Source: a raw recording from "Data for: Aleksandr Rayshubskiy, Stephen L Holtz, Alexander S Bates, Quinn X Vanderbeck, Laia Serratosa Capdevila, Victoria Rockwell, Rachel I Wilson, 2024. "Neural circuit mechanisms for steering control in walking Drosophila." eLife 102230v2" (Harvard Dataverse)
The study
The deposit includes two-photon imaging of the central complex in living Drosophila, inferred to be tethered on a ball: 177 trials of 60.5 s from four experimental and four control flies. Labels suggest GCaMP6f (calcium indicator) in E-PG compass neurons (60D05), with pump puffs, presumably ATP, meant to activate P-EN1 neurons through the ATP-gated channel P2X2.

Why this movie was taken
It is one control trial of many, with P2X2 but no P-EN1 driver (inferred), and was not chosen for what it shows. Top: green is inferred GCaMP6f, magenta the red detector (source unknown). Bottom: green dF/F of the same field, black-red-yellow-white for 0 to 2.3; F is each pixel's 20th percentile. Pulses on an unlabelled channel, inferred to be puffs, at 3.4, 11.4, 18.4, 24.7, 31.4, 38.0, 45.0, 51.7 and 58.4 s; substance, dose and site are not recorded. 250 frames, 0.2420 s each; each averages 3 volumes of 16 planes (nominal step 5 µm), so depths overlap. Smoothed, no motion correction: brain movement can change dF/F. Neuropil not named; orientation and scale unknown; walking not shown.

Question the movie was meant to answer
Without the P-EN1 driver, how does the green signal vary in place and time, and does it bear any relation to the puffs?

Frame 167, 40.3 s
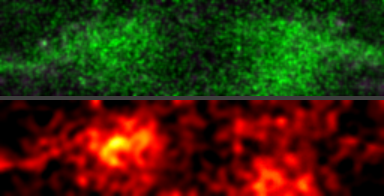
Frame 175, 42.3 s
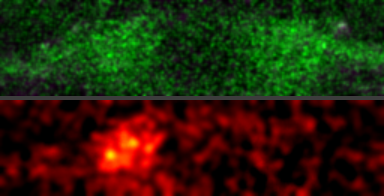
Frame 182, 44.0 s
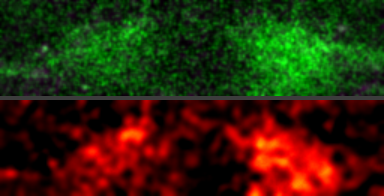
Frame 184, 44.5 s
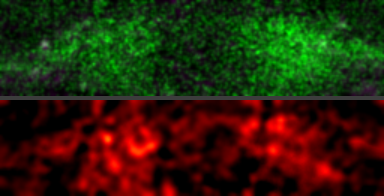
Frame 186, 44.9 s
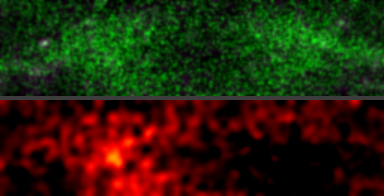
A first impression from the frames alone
The apparent two-site competition may be one bump straddling a poorly sampled arc. Seen: when both sites are active, their domains look roughly mirror-symmetric. At 41.3 and 44.0 s each is a diagonal leaning toward the upper part of the dim middle, and at 44.5 s patches on both sides again sit on that inner side. Handovers through visible middle neurites (20.7, 36.4-37.2, 46.7 s) use the opposite, field-edge side. Inference: the ring may have two arcs joining the regions, one visible along the field edge and one dim, too deep or too sparse to register. A single bump on the dim arc would show only its two flanks. This is an alternative to the notes' competing bumps and to jumping. The 40.3 s pattern, edge-weighted in the old region, fits less well.

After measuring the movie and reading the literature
Two glowing spots may be one hidden bump
In one four-second episode, when both sides of a fly's ring-shaped compass glowed together, the dim part of the ring between them was also brighter in 13 of 18 frames, so the apparent two-spot contest may be one broad patch of activity seen through a poorly imaged stretch, though two real patches are not excluded.

The decisive test, looking at the planes separately, was not possible. The case rests on one episode of 18 frames in one movie, and one control test went against the model.

E-PG neurons tile the ellipsoid-body ring and normally hold one bump. Here two lateral regions glow together at 40-44.5 s across a dim middle. The reader's pattern is real: the average domains are mirror diagonals leaning to the upper middle (tilt -0.41 and +0.24), although the same tilts appear at 163-165 when the left dominates, and frame 167 is an exception. The 36 s handover instead sweeps the field edge.

A hidden arc exists. Flies 19, 22 and 01 show an upper arc in a similar view, and fly 04's own dim arc lights in another trial when the left bump reaches its inner side. In four other flies, 60 of 61 frames with both upper flanks active had an active top, although neighbouring sectors overlap. With opposite lateral sectors active, the top or bottom arc was active in 52 of 57 frames, and neither in 5.

In the disputed window the dim arc passes its earlier 95th percentile in 13 of 18 frames, against 2 for the hole and 1 for the bottom. A direction estimate withholding the arc predicts its brightness. A model of scattered light predicts 0.031 of the observed 0.037; the excess is positive in 14 of 18 frames and larger than in any of 29 held-out blocks.

Against this, the same model leaves a bottom excess in 16 of 18 frames, which a non-negative fit removes. Without the arc only 2 of 18 frames are single-peaked. With it 16 are, but the scaling of the arc is partly circular. Flanks do not trade amplitude, and left amplitude follows brain movement in this window (r=0.80). The window also follows the 38.0 s pulse, though the left bump began before it; one episode cannot test a puff effect.

The projection could have produced the two-spot look: depths were averaged, three volumes merged and the ring is oblique. The paper (PMC12279373) reslices to coronal wedges and reports a single bump. Broad weak bumps are known (PMC12321575). One broad domain over the dim arc is favoured at about 60%, two domains about 25%. The lit arc is seen; that the patch is one, and why the arc is dim, are inferred. What remains new is mainly a caution about flattened oblique rings.

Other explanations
Two simultaneous domains (about 25%): for, only 2 of 18 frames single-peaked without the arc, right flickers while left fades, no flank trade-off, frames 167, 177 and 179; 5 of 57 laterally co-active frames in other flies show neither arc active. Against, arc excess in 14 of 18 frames, and both domains lean to the same arc.
Fast hopping blurred by 0.242 s averaging and indicator decay (about 10%): for, right changes within one or two frames. Against, decay alone seems too short; the right fell from 0.28 to 0.06 in two frames at 36 s while the left stays up for about 2 s.
Scatter or motion alone (about 5%): scatter contributes most of the arc signal (0.031 of 0.037 predicted), and the bottom control failed, so it is not fully excluded. Motion does not remove the excess, but left amplitude tracks vertical shift in the window (r=0.80).
Puff: cannot tell. The window follows the 38.0 s pulse (13 both-active frames in the next 4 s); 4 follow 45.0 s, 1 follows 58.4 s, and none follow the other six. The left bump had begun at 36.4 s, before the pulse. With one episode this is not a test.

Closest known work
Nearest: PMC12279373 (opened, passages). Same data; single EPG bump and coronal reslicing. Left over: a caution that the unresliced projection can resemble two-site competition, and an unresolved few frames.
PMC5440168 (opened, passages): E-PG bump and widths in ellipsoid-body volumes by wedges. No poorly sampled arc.
PMC12321575 (opened, passages): bump becomes broader and weaker with less informative cues, so a broad weak bump would be ordinary. Measured in the protocerebral bridge; cues here are unknown.
PMC9584540 (abstract only): theory of multiple bumps in ring networks.
PMC4704792, an id recalled from memory, was not available.

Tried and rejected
Raw sector correlations: seeds share local noise. Display dF/F: biased baseline on the right. Phase maps: do not resolve fly04's dim arc. Adjacent-flank counts in other flies: kept but weak, since neighbours overlap; opposite-sector counts were added. The scatter test's bottom-middle control came out against the model under ordinary least squares, so the top excess is not treated as decisive. The harmonic test with the arc included is partly circular. Direction within 167-184 is erratic and was not used as a trajectory. My earlier statement that the pulses do not lie near the episode was wrong: it follows one by about 2 s. Single-plane tests could not be run.

